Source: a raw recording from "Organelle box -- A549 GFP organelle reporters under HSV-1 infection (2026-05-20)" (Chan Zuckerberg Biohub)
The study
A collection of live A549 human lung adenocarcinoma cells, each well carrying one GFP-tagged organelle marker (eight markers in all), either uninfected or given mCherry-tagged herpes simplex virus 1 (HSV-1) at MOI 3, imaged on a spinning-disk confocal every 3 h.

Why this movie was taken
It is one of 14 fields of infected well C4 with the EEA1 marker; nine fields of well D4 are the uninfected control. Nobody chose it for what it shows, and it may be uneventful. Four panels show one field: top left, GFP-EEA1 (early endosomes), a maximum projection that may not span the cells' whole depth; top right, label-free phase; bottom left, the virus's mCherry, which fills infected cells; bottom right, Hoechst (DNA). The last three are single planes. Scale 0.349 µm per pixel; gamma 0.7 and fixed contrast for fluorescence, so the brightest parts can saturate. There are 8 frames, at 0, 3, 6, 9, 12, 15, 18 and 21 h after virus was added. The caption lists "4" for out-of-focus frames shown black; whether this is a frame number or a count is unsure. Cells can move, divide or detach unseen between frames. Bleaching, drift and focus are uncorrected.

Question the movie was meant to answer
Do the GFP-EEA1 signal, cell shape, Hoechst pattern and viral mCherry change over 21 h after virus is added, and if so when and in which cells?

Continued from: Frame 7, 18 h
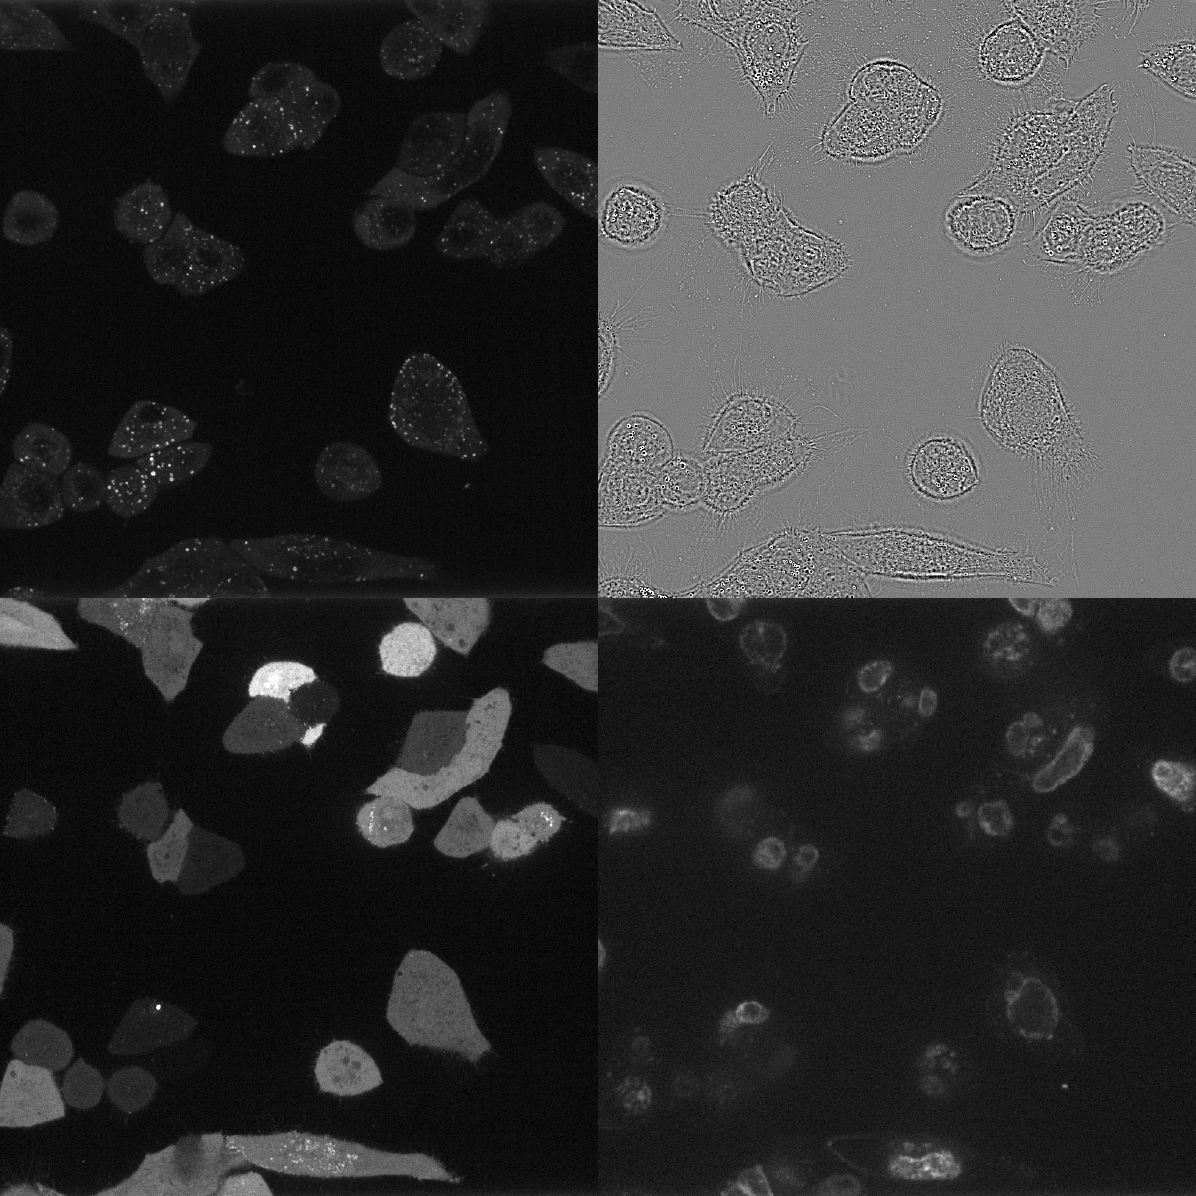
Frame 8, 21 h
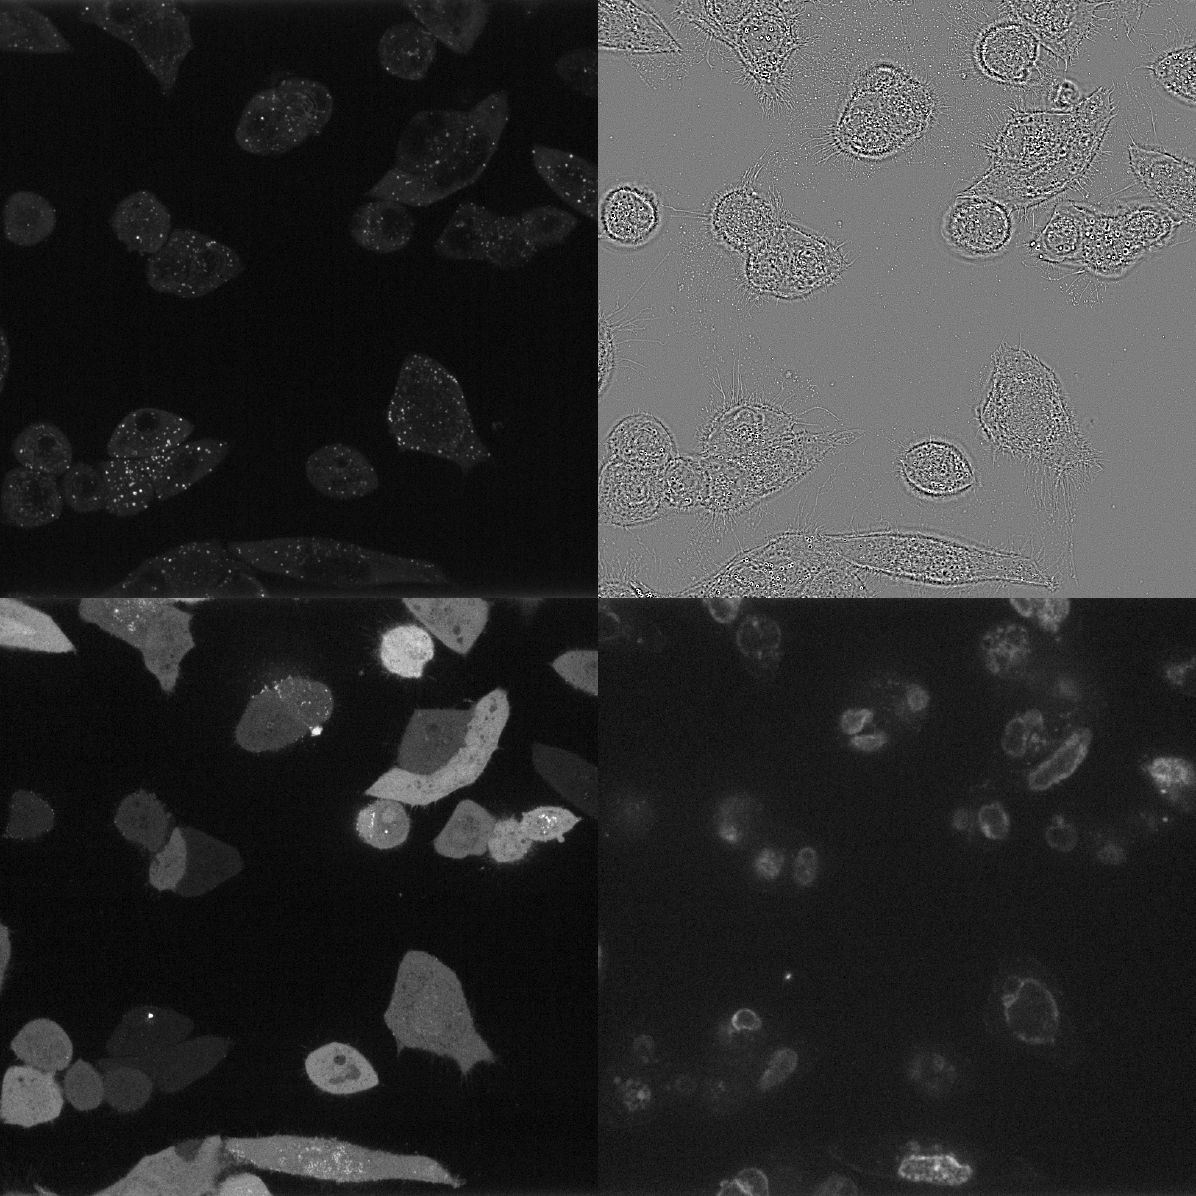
The infection has probably now cost the field one of its most heavily infected cells. The brightest mCherry cell of the upper island and its rimmed nucleus are gone, leaving a bright remnant and scattered Hoechst specks, so it lysed or detached. Its formerly dark neighbour is now dimly mCherry-positive, at about a fifth of the lost cell's level, with bright specks along its edge. It may have started its own viral expression and picked up debris; fusion is less likely, because mixing should have left it much brighter, though one plane cannot exclude it.

Elsewhere, infection continues slowly. Lower-left island cells, including the elongated one, have become positive or brightened, while most strong cells are on a plateau. The first positive cell has reshaped its edges without further overall shrinkage, remains attached and keeps many EEA1 puncta. In the lower central cell, mCherry-free spaces have enlarged about threefold and overlap patchy Hoechst, favouring a nuclear origin.

Early endosomes therefore persist through 21 h, but EEA1 puncta are sparser and dimmer, and the island's weakly positive cells keep the brightest. Uninfected fields keep their puncta, so bleaching alone does not explain the loss. Release of EEA1 from endosomes or failure to replace it after host shutoff are possible causes.

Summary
HSV-1 sends its genome to the nucleus, where viral genes are expressed and DNA is replicated. The host cell meanwhile keeps sorting internalised cargo in EEA1-positive early endosomes. At 0 h the A549 cells formed flat islands with many separate EEA1 puncta and no mCherry. By 3 h one cell expressed the reporter and many reporter-negative cells had begun to retract. By 6 h the islands were breaking up and covered about a third less area than at the start, with that cell strongly positive and several others faint. By 12 h most cells were positive, at very different levels, and many nuclei had Hoechst rims around dim interiors, probably chromatin displaced by viral replication compartments. From 15 to 21 h late cells kept switching on while the first plateaued. It retracted by 18 h but stayed attached. One of the brightest cells was lost between 18 and 21 h, probably by lysis or detachment. EEA1 puncta persisted to 21 h but fell to less than half their starting density. The 9 h frame is black.

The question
The movie answers it largely when set beside uninfected fields. Viral mCherry rises in one cell at 3 h, several at 6 h and most by 12 h, with lower-left island cells following at 15–21 h. Cell shape changes in most cells by 3–6 h, before most show reporter. Two other infected fields also lost close to 30% of their covered area by 6 h, whereas three uninfected fields kept or gained cover, so early retraction follows the inoculum rather than imaging. Dim-centred nuclei appear in the first cell at 6 h and are common from 12 h (about a third to two thirds of measurable nuclei), against about 2% in uninfected fields. EEA1 puncta keep their density and brightness for 21 h in two uninfected fields measured closely, but decline here. By 15–21 h bright puncta are scarcest in the cells with most mCherry, so bleaching alone is not the cause, although rounding or failure to replace GFP-EEA1 after host shutoff could contribute. Other work saw EEA1 endosomes gather beside the nucleus and later spread again (PMC7948757); no obvious gathering is seen in the first positive cell. All uninfected fields come from one well and all infected fields from another, so well effects are not excluded.

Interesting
1. Early onset did not predict high output. The first positive cell plateaued from about 12 h. In the upper island, the cell already positive at 6 h stayed dim, while its neighbour, then negative, became about eight times brighter by 18 h. Cell state may limit viral expression separately from entry time, though rounding also concentrates signal. Confidence is high for the difference, low for the cause. Volume-corrected tracking across fields, with genome counts by FISH, would test this.

2. Rimmed nuclei appeared at 12 h in lower-left island cells with barely detectable mCherry. Their rarity in uninfected fields makes viral replication before strong reporter the likelier reading, though stress in exposed cells could also reorganise chromatin. Confidence is moderate. ICP8 staining with Hoechst z-stacks would separate these.

3. The lower central cell developed mCherry-free spaces by 18 h that enlarged about threefold by 21 h and overlapped patchy Hoechst. They may be nuclear compartments or fragments that exclude the reporter, or vacuoles. Confidence in a nuclear origin is low to moderate. Lamin and ICP8 staining, or correlative electron microscopy, would decide.

